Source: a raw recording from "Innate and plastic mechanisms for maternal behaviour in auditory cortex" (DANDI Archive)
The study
Isolated mouse pups emit ultrasonic distress calls, and virgin females can learn to retrieve them while co-housed with a mother and litter. The authors image calcium in excitatory or inhibitory neurons of female auditory cortex during tones, pup calls and altered calls, to ask how much call sensitivity is innate and how experience and oxytocin shape it.

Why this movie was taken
It is a baseline recording from virgin female NV28 (C57BL/6), before co-housing; her series also includes first retrieval and 24 h later. Pup calls with changed inter-syllable intervals were played; the session name includes 61f, listed as a prototypical call. Sound times are not stored. In vivo two-photon imaging, one grey panel: a calcium indicator (type not recorded) in inhibitory neurons, brighter as calcium rises with firing. 3.9 frames/s; 232 frames, 0 to 59.14 s, cut from late in a 2020-frame recording. Running mean of 3 frames (0.8 s) and slight smoothing blur fast changes; fixed contrast, gamma 0.85; no motion or bleaching correction, so the image may shift. Scale not recorded; view may be rotated or mirrored.

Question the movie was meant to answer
Do inhibitory neurons in a pup-naive female change in brightness while tempo-altered calls are played, and if so which cells, when and how strongly?

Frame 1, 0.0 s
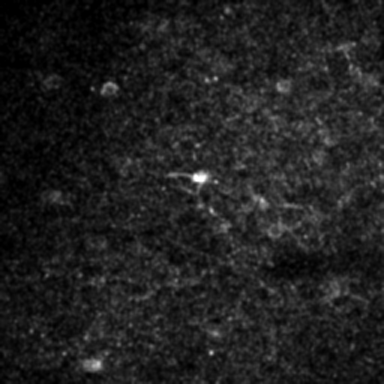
The sparse cell bodies here belong to inhibitory interneurons of auditory cortex, which release GABA onto neighbouring excitatory cells and onto each other, and so set how strongly and how precisely the circuit answers sound. When such a cell spikes, calcium enters through voltage-gated channels and binds the indicator, so brightness rises within fractions of a second and decays more slowly. Because this virgin female has not yet been co-housed with pups, the recording asks whether her interneurons already respond to pup calls, and whether altering the gaps between syllables matters.

At this moment most labelled cells appear to be at low calcium. Several are faint rings, with indicator filling the cytoplasm but largely absent from the nucleus, as in healthy cells expressing it. One central interneuron is far brighter, its soma filled and its proximal dendrites traceable; another soma, far from it near the field's edge, is moderately bright. The central cell may be firing, but high expression or a nucleus filled with indicator would look the same in one frame. The speckled background is probably fine dendrites and axons of labelled cells, and the dark elongated gap is probably a blood vessel. Only changes over time can separate activity from expression.

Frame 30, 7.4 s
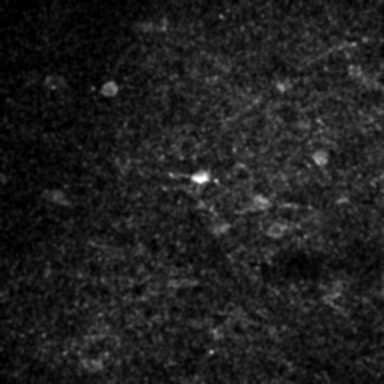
The cortex probably moves through the imaging depth during these first seconds, so most changes in interneuron brightness are not yet evidence of firing. The central interneuron does not stay bright: it fades to about half its starting level by 3.3 s and recovers by 4.9 s. The lower-left soma dims by 2 s, returns at 3.6 to 4.6 s and then fades to a faint outline, while the upper-left soma brightens at 4 to 5 s and changes from a ring to a nearly filled disc, as if the section had moved from its nucleus toward its cytoplasmic cap. Different lengths of neurite also come into view. Such rises and falls in separate cells could be selective firing, but neurites appearing and vanishing point to a shifted plane.

The interneuron to the right of the central cell fluctuates rather than climbing steadily. It is faint, nearly disappears at about 3.6 s, is clear at 4.9 to 5.4 s, dips, and begins to brighten again only at 7.4 s. That last step may be the start of spiking that lets calcium in.

The central cell's repeated return to high brightness fits heavy expression or sustained firing, with displacement supplying much of its flicker. Without sound times, none of this can be tied to a call.

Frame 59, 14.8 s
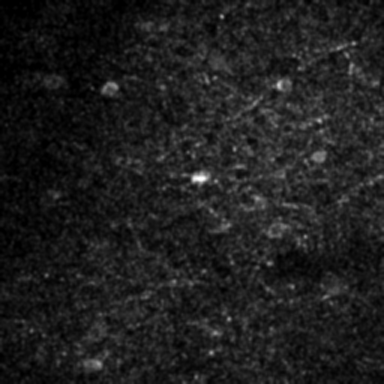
Several interneurons probably fire in overlapping bouts, giving the strongest evidence of activity so far. The round right-hand interneuron starts first, roughly doubling by 7.9 s and staying bright to about 11.3 s, with its maximum near 11.0 s; it then falls to a dim disc by 12.8 s, as expected if spiking was sustained and calcium was then cleared. The central cell is brightest at 8.4 to 9.0 s, when its soma and proximal dendrites brighten together. It dips at 10.0 s, rebounds by 10.5 s and subsides only after about 11.5 s. It therefore varies strongly on top of a high baseline, although a depth shift could cause part of that.

Near 11 s the activity is shared. The soma above the right-hand cell more than doubles between 10.2 and 11.0 s, a small soma just below the central cell brightens too, and the soma near the top edge follows, peaking at about 11.5 s and fading by 14 s. Meanwhile the general neuropil hardly changes and the ring-shaped soma beyond them stays in view, which favours calcium over movement. A common input is plausible, whether sound or a change in arousal, but these frames cannot show call selectivity.

By 14.8 s the plane has shifted enough to reveal new neurites.

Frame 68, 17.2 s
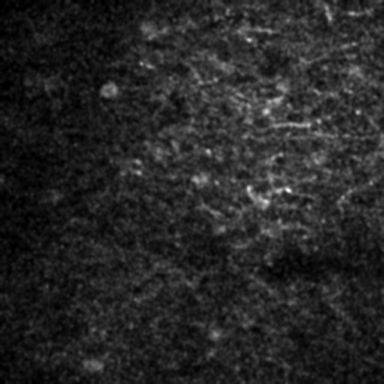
Two things probably happen together here: the cortex shifts in depth, and calcium rises across the fine processes of the interneurons. The shift comes first. Up to 15.6 s the same cells stay in view and the central interneuron is bright with a traceable process. From 15.9 s its soma fades, reaching a dim patch by 17.2 s, while the ring-shaped soma below and to its right loses its outline and the upper-left soma becomes a filled disc. Calcium clearance could dim a cell but would not change outlines in this way.

Between 16.9 and 17.2 s many neurites light up together around and to the right of the central cell, and the neuropil there is about 60% brighter than at 15.6 s. Even the sparsely labelled tissue far to the left brightens. Displacement can exchange one neurite for another, but the earlier fading of the central cell came with a much smaller rise in overall brightness. A shared calcium entry into dendrites and axons is therefore likely. In striatum, where a single interneuron class was labelled, synchronous neuropil signals mostly reflected spikes spreading through many cells' arbors (PMC6338468).

A bout of movement could raise neuropil activity and displace the brain at once; movement was not recorded.

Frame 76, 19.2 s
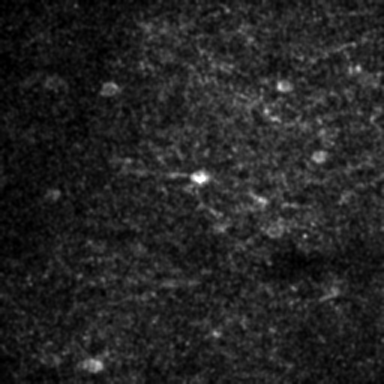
The interneurons' neuropil reaches the peak of a calcium surge and then begins to clear it. Overall neuropil brightness is greatest at 17.4 s, about 80% above its level at 15.6 s, and declines through 17.9 s with a smaller second swell near 18.7 s. At 17.7 s the neurites are still bright although the right-hand somata, the ring-shaped soma below and the long upper-right neurite are already back in view. The fading of the neurites therefore does not simply reflect cell bodies replacing them in the section.

The cortex also settles back toward its earlier depth. The right-hand interneuron and the one above it return with dark-centred rings by 18.2 to 18.4 s. The soma above becomes about twice as bright as at 17.2 s and then eases by 19.2 s, so re-centring may be joined by some calcium entry.

The central interneuron recovers modestly by 17.9 s, then brightens sharply between 18.4 and 18.9 s. That may be a burst of spikes, but its leftward process and the ring-shaped soma below and to its right sharpen at the same time, so the section may simply be reaching its brightest part. No call response can be assigned.

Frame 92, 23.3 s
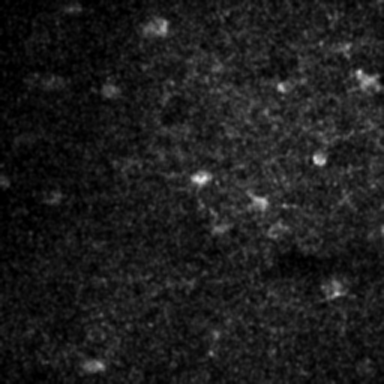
The right-hand interneuron very probably fires a bout of spikes. Its soma goes from a dim disc at 19.2 s to intensely bright by 20.5 s, stays bright through 22.0 s and has dimmed by 22.5 s. Its signal more than doubles between 19.5 and 20.5 s while the general neuropil dims, and during the first dimming the central cell and its leftward process hold steady, so calcium entry and clearance explain this better than displacement. It is a second bout like the one near 8 to 11 s, but repetition alone cannot show that calls drive it.

The bout is not private. The soma above brightens by about half over the same second, and the soma near the top edge rises from 20.0 s to a peak near 21.8 s. The central interneuron brightens in step and stays high from 20.2 to 22.5 s, consistent with sustained firing. Some recovery of depth contributes, since the bent structure beside it fades as these cells rise.

The central cell's abrupt fading by 23.3 s is not safely calcium clearance: its process fades too, while somata near the right edge and beside the presumed vessel emerge where mainly neurites lay, indicating another depth shift.

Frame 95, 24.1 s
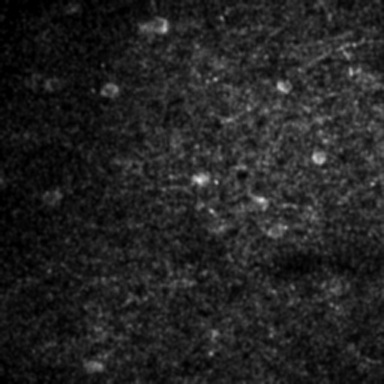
The cortex is still moving in depth relative to the optical section, so these somatic brightness changes say little about interneuron firing. The upper-left soma turns from a filled disc into a dark-centred ring by 23.8 s, as expected when the section passes from its cytoplasmic cap to its nucleus. Over the same 0.8 s, the somata near the right edge and below the presumed vessel fade, and a long neurite appears at the upper right. Calcium clearance could dim somata, but would not reveal new processes and nuclei together. This supports displacement as the main cause of the central cell's fading at 23.3 s.

The neuropil, which had stayed at its usual level during that fading, begins to brighten by 24.1 s, so a calcium rise in fine processes may be starting.

A small round dark spot stands out again beside the central interneuron, probably an unlabelled cell body or a capillary in cross-section.

The right-hand interneuron stays in view and dims only modestly, its bright rim becoming more even by 24.1 s. Residual calcium clearance may contribute, but no new firing bout is evident.

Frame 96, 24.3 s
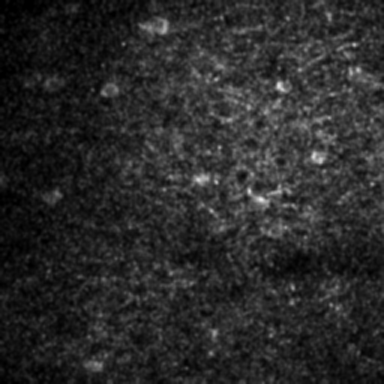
Calcium is probably rising across the interneurons' fine dendrites and axons together. In about a quarter of a second the neuropil on the densely labelled side brightens by nearly a third, and the sparse tissue to the left and below brightens as well, while the same cell bodies remain in view. The depth shift at 23.3 s moved cells in and out of focus without any such general rise, so displacement alone does not explain this step.

The bright structure below and to the right of the central interneuron gains a second arm and forms a shallow V, probably dendrites branching from a soma mostly outside the section. Calcium entry can account for its brightening, and a small remaining depth change may reveal the new arm.

More round dark spots appear near the one beside the central cell, because the labelled neuropil around them is brighter. Several such spots favour unlabelled cell bodies, probably excitatory neurons, over a single capillary, though small vessels remain possible. In cortex generally, interneuron axons contact such somata, but these frames do not resolve synapses.

The somata do not join in: the central interneuron dims slightly and the right-hand one shows no new bout.

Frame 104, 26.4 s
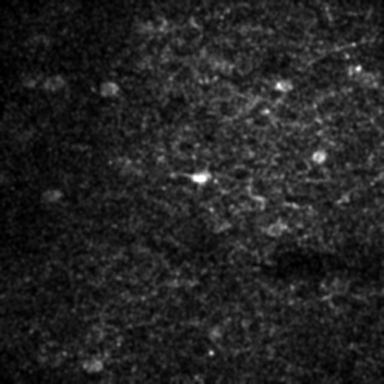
The interneurons' neuropil completes a field-wide calcium surge. It peaks at 24.8 s at about twice its brightness at 23.3 s, with the sparsely labelled left side doubling too, and has lost much of this rise by 25.3 s. Cell bodies and the long upper-right neurite stay in place through the peak, so shared calcium entry into fine processes is likelier than a change of plane. The right-hand soma is only a faint ring then, so the surge is not its own firing.

The cortex also moves back and forth, and most of the central interneuron's flicker is probably displacement. Its soma and leftward process brighten by 25.1 s, weaken by 25.6 s and return by 26.4 s. The V-shaped dendrites do the reverse, standing out at 24.6 and 25.6 s and weakening at 25.1 and 26.4 s, while the ring-shaped soma below them sharpens with the central cell. The same pairing at 18.4 to 18.9 s makes a spike burst less likely there too.

Similar views at 25.1 and 26.4 s give no evidence of a net calcium change in the central cell. The right-hand interneuron goes from a faint ring to a bright disc by 25.6 s and remains brighter at 26.4 s, possibly a modest calcium rise.

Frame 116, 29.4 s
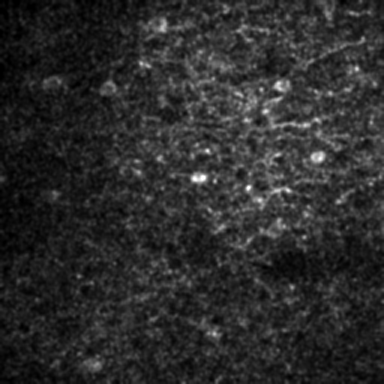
The right-hand interneuron probably fires another bout of spikes, its third clear one, and neighbours share it. Its soma brightens from a ring at 26.9 s to a filled disc by 27.4 s, peaks near 27.9 s, dims from 28.4 s and is a dark-centred ring again by 29.4 s. The soma above it rises over the same second, to about one and a half times its 26.4 s brightness by 27.6 s, and falls to less than half its peak by 28.7 s. The soma near the top edge emerges by 26.9 s and is brightest near 28.2 s, and the small soma just below the central cell brightens too. A depth shift could contribute to each, but several cells peaking within a second while the general neuropil dims slightly favours a shared bout. The three bouts are irregularly spaced, so spontaneous firing and sound-driven input both remain possible.

From 28.9 to 29.4 s the neuropil brightens by about half, and many neurites light up across its upper right while the somata and the long upper-right neurite remain in view. This repeats the surges near 17.4 and 24.8 s and is probably calcium entering many fine processes together. The upper-left soma's change to a ring shows that a smaller depth shift accompanies it.

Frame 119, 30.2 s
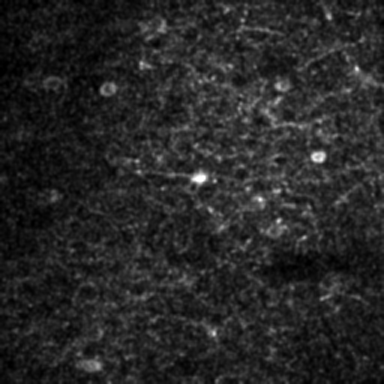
The neuropil surge crests and starts to clear. It is brightest at 29.7 s, about 70% above its level at 28.7 s, and falls steadily to 30.2 s with the neurites dimming together in place. Many of the same fibres and bright points that lit up near 17.4 s do so again, including a horizontal neurite and a short curved one beneath the soma above the right-hand cell. Recurrence would also follow a return to the same depth, but here the somata, the dark vessel and the long upper-right neurite change little. The same arbors are therefore probably being activated again.

A smaller depth shift continues. The central interneuron's soma and leftward process strengthen by 30.0 s and are clearest at 30.2 s, while the V-shaped dendrites and a small bright spot beside them fade. One of the upper-left somata sharpens into a complete ring, and fine processes come into view below the presumed vessel. This brightening of the central cell is thus mostly re-centring.

The right-hand interneuron's cytoplasmic rim is modestly brighter at 30.2 s while its dark centre persists and the soma above it dims. That could be the start of renewed spiking, but a better-centred section would look similar, so this is not yet a fourth bout.

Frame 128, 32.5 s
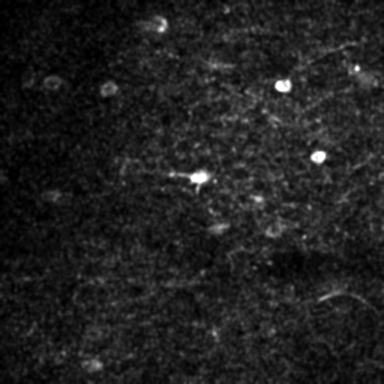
Several interneurons probably become active within about a second of one another, the most coordinated firing so far. The right-hand interneuron goes from a dim ring at 31.0 s to a bright soma by 31.7 s, its likely fourth bout; its dimming after 30.2 s means that earlier brightening was not the start. The soma above it, faint and partial at first, rises steeply by 31.7 s and is intense by 32.3 s. The central cell follows, brightening mainly between 31.7 and 32.3 s along with its leftward process and a short second dendrite, while the soma near the top edge gains a bright rim.

Depth shift contributes: the central cell first dims as branching neurites appear below it, and a curved process later emerges below the vessel. However, the upper-left rings change little from 31.7 to 32.5 s, so displacement alone is unlikely to explain such strong, selective rises. A shared input is plausible, whether sound or a movement-linked arousal change, but cannot be identified without sound times.

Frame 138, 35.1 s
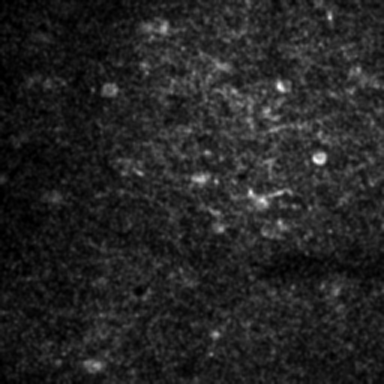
The coordinated firing bout is probably ending, and the interneurons are clearing their calcium. The right-hand cell, the soma above it and the central cell all stay intense to about 33.3 s, then decline over roughly a second. By 34.3 to 34.6 s the soma above is a modest dark-centred ring and the right-hand cell a dimmer ring, while the central cell has lost its short second dendrite but remains bright, perhaps through residual spiking or high expression.

A brief depth shift near 33.8 s contributes, as the V-shaped dendrites show faintly. However, the section largely returns by 34.6 s, with the central cell's leftward process and one upper-left ring still present, yet the two right-hand somata stay much dimmer than at 33.0 s. This strengthens the case for a real shared calcium rise, though not for calls as its cause.

By 35.1 s the cortex shifts again: the central soma and process fade as the V-shaped dendrites and upper neuropil emerge, so that late drop is mostly displacement.

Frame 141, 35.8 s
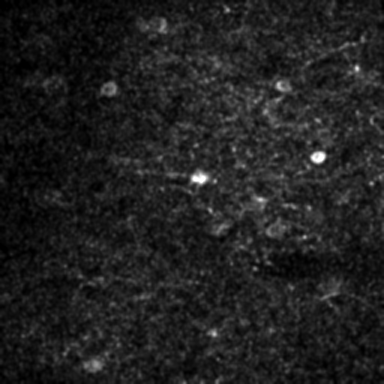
The right-hand interneuron probably begins a fifth firing bout. A dim ring at 34.6 s, its soma is already bright-rimmed at 35.1 s, holds through 35.3 s, and is intense and almost filled by 35.6 to 35.8 s. The section is roughly back at its 34.6 s depth, with the central cell's leftward process in view again, so the large difference between the two times favours calcium entry, although the shift may have added to the last step. The soma above it goes from a bright patch to a modest dark-centred ring, so this bout is not shared by that neighbour as the one near 32 s was.

The central interneuron's sharp brightening is mostly displacement. Its soma and process return after 35.3 s just as the V-shaped dendrites and upper neuropil fade, the upper-left soma becomes a ring, and new neurites appear at the upper right and below the vessel. Some firing could be hidden within that rise.

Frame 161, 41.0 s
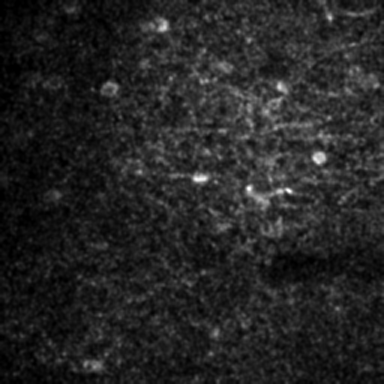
The right-hand interneuron probably keeps firing through its fifth bout, which lasts at least three seconds. Its soma is intense at 35.8 s and still very bright at 37.6 and 38.4 s, while the soma above it stays a modest ring. The dip at 36.6 s coincides with a brief depth shift, so it need not be a pause in spiking. By 40.2 s the cell is a dimmer disc, which favours some calcium clearance.

Other cells join in part. The soma near the top edge roughly doubles by 37.6 s, and the lower-left soma brightens from 37.4 s to a peak near 38.4 s. The central interneuron is about a quarter brighter and fuller at 38.4 to 39.2 s than at 35.8 s; the long upper-right neurite is visible at both times, so a modest calcium rise is possible. Its soma narrows by 40.2 s.

Between 40.5 and 41.0 s the neuropil brightens by almost half, and the V-shaped dendrites and fibres across the right-hand neuropil light up together. The cell bodies remain recognisable and the far-left tissue brightens a little too, so this is probably another shared calcium surge in fine processes. A depth shift accompanies it, as the central cell's dimming from 40.5 to 40.7 s suggests.

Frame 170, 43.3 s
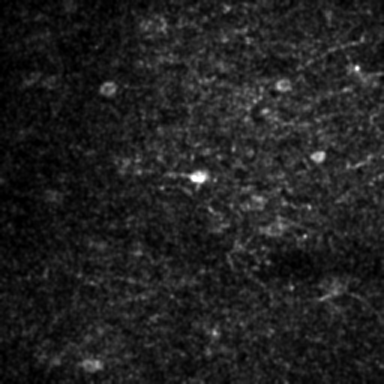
The neuropil probably goes through two calcium surges in quick succession. The one already under way peaks at 41.2 s, about 60% above its 40.5 s level, and falls by 42.0 s; a smaller one peaks at 42.5 s and is largely over by 43.3 s. The horizontal fibres and the short process beneath the soma above the right-hand cell light up again, as near 17.4 and 29.7 s, while cell bodies remain in view. A return to the same depth could contribute, but two rises and falls in overall brightness within two seconds, amid fairly stable somata, favour shared activity.

The cortex also drifts. The V-shaped dendrites fade from 41.7 s and are largely gone by 43.0 s, and the soma above the right-hand cell passes from a bright patch to a dark-centred ring.

The right-hand interneuron dims between 41.0 and 41.7 s while the V-shaped dendrites remain, which fits calcium clearance after activity that outlasted the dip at 40.2 s. It brightens slightly by 43.3 s, but its outline changes too, so renewed spiking is only possible.

The central interneuron strengthens from 42.0 s and is intense by 43.0 to 43.3 s, showing a short downward dendrite. Re-centring explains much of this and leaves room for firing.

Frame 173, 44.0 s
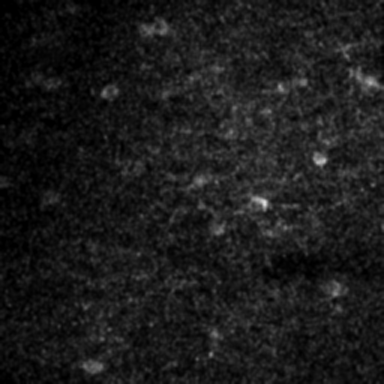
The cortex shifts in depth again, so the central interneuron's fall from intense at 43.3 s to a dim patch by 44.0 s is mostly displacement, not calcium clearance. Over the same 0.7 s, the long upper-right neurite disappears, the ring-shaped soma above the right-hand cell gives way to two small spots, and the soma below the vessel loses its process and becomes rounder. Clearance could dim these cells, but would not swap their parts.

As the central cell fades, the structure below and to its right strengthens from a faint patch into a bright bent arc around a darker interior. Calcium entry may add to this, but the timing fits the repeated seesaw. If this is the earlier V, I may have misread it as dendrites alone: the arc could be the cytoplasmic rim of a cell body.

The right-hand interneuron stays fairly bright while its outline rounds, so its calcium may still be raised, but no new bout is evident.

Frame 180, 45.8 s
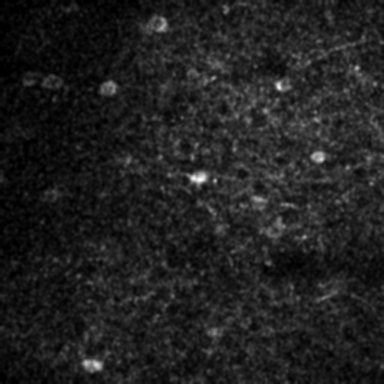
The cortex returns through the optical section, so most of this interval again reflects displacement rather than interneuron firing. The central interneuron recovers modestly by 44.3 s, then becomes intense between 45.1 and 45.3 s and holds there. Over the same recovery, the long upper-right neurite re-emerges, the far-left rings sharpen, and the soma below the vessel gives way to thin processes. The round dark spots, probably unlabelled somata, also stand out again. A spike burst could add to the central cell's sharp step, but its timing makes that hard to separate from re-centring. The lower-left soma brightens alongside it, with the same ambiguity.

The bent arc shrinks to a short bar as the central cell returns, repeating the seesaw without settling whether it is a soma rim or dendrites.

The right-hand interneuron stays fairly bright while its dark centre becomes clearer, so its calcium may remain raised, but no new bout is evident. The soma above it becomes a lopsided ring, brighter on one side, which a changed section explains adequately.

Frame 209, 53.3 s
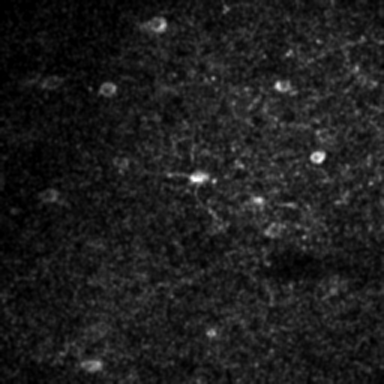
The right-hand interneuron probably finishes clearing calcium from its long active period, stays quiet for several seconds, then fires again. It dims by 47.1 s while the soma above it keeps its lopsided ring. It remains a faint ring at 49.7 s and only modestly brighter at 50.7 to 52.0 s, although the central cell has returned to view. By 53.3 s its cytoplasmic rim is intense around a dark nucleus. Rings in other somata, including the upper-left one, sharpen then too, so a better-centred section contributes, but their smaller rise favours a sixth bout.

The central interneuron's near-disappearance at 48.4 s is mostly displacement, as the bent structure brightens and the lower-left soma fades. It recovers by 50.7 s and then holds steady, giving no clear new bout. A thin process curving down from its soma, probably a dendrite, is now traceable.

The bent structure stays visible beside the bright central cell from 49.7 s, so their seesaw is not strict.

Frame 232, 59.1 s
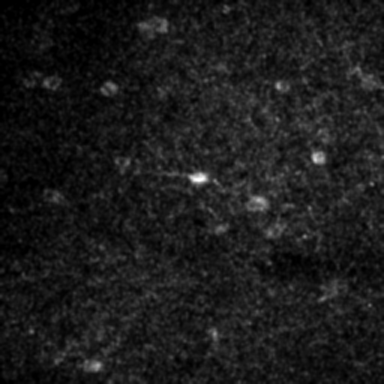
The right-hand interneuron probably sustains its sixth firing bout for at least two seconds, then clears its calcium. Its soma is intense and filled at 55.3 s, then dims gradually through 57.1 s to a modest ring at 58.1 s. The section at 58.1 s resembles that at 53.3 s, with the upper-right neurite and the ring-shaped soma above the vessel in both, so the cell's large drop favours calcium clearance over displacement. The central interneuron, by contrast, remains as bright or brighter.

Neighbours probably share the middle of this bout. At 54.3 s a depth shift dims the central cell and the soma above the right-hand cell together. By 55.3 to 55.6 s the soma above is half again as bright as at 53.3 s and then falls away by 56.6 s, and the small soma just below the central cell roughly triples to a peak near 54.8 s. The bent structure is also brightest then. Re-centring contributes, but the soma above overshoots too far for simple recovery, and the general neuropil hardly changes.

By 59.1 s the bent structure is an oval rim around a darker interior, so it is probably a cell body, and my V-shaped dendrites were likely its rim and proximal processes.

Right-hand activity is thus recurrent and often shared, but its relation to calls remains unknown without sound times.

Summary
Inhibitory interneurons release GABA onto nearby neurons and so shape how auditory cortex responds to sound. Their spikes admit calcium, which the indicator reports as brightness that builds during firing and declines as calcium is cleared. Two kinds of activity stand out in this pup-naive female. First, a few somata fire in bouts lasting seconds. The right-hand interneuron probably fired six times, near 7.7–11.3, 20.2–22.0, 27.4–28.2, 31.5–33.5, 35.1 to at least 38.4 (probably beyond 41) and 53.3–57 s. The soma above it brightened with all but the fifth, most strongly near 32.5 s, and the soma near the top edge usually followed within about a second. Second, the neuropil of fine dendrites and axons brightened across the field in brief surges peaking at 17.4, 24.8, 29.7 and 41.2 s, by roughly 60–100% of its displayed level, with a smaller one at 42.5 s. Many of the same neurites lit up each time while somata stayed in view, so these were probably shared calcium rises. The central cell was often bright, from high expression, sustained firing or both. The cortex also moved repeatedly through the optical section, notably at 15.9–17.2, 23.3–26.4, 43.5–44.0 and 47.7–49.3 s, so many dimmings, especially the central cell's, were mostly displacement.

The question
The movie answers this partly. Some interneurons, and the neuropil as a whole, very probably change calcium during the session, but nothing here shows that calls cause it. The best single-cell evidence is the right-hand cell, which more than doubled from 19.5 to 20.5 s while the neuropil dimmed, and fell from intense at 55.3 s to a modest ring at 58.1 s, in a section resembling 53.3 s. The best multi-cell event is the rise at 31.0–32.5 s, declining by 34.6 s. The neuropil surges are separable from displacement because shifts at 44 and 48 s exchanged cells without brightening the field, although some displacement accompanied the surges, especially near 17 s. True fractional changes are unknown because the display sets the dark level. Surges and bouts are irregularly spaced. Without sound times, silent controls or a matched post-experience comparison, sensitivity to calls, tempo or experience cannot be judged.

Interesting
1. The neuropil surges engage many processes at once while few visible somata join in. In striatal cholinergic interneurons, such synchronous neuropil signals mostly reflect spikes spreading through the arbors of many cells, including unseen ones (PMC6338468); here the source could instead be long-range axons, sound or arousal. Similar surges occur in a recording from the same mouse 24 h after first retrieval, with different sounds, so they are not peculiar to this session. I am fairly confident of the surges, not their cause. A calcium-independent reference and logged sounds and movement would test it.

2. Soma brightening tended to follow neuropil surges by about 3 s: 17.4 then 20.5, 24.8 then 27.9, 29.7 then 32.8 s. Yet the bouts near 11 and 55 s had no clear preceding surge, and those at 41–42.5 s had no strong sequel. The cells are not independent of each other, so this may be chance, or a slow arousal sequence. In visual cortex, locomotion raises activity in several interneuron classes (PMC5030095). Recording pupil and running over many trials would test it.

3. The right-hand interneuron and the soma above it brighten together repeatedly, far more than time-shifted traces would. Common input, arousal or electrical coupling could contribute, and shared depth shifts may inflate the match. Motion-corrected volume imaging and paired recordings would separate these; later subtype staining could identify the cells.

4. The central interneuron is bright whenever well centred, without a clearly dark nucleus. It may express heavily, fire tonically or be unhealthy with indicator in its nucleus. Depth stacks, a reference fluorophore and targeted electrical recording would distinguish these.

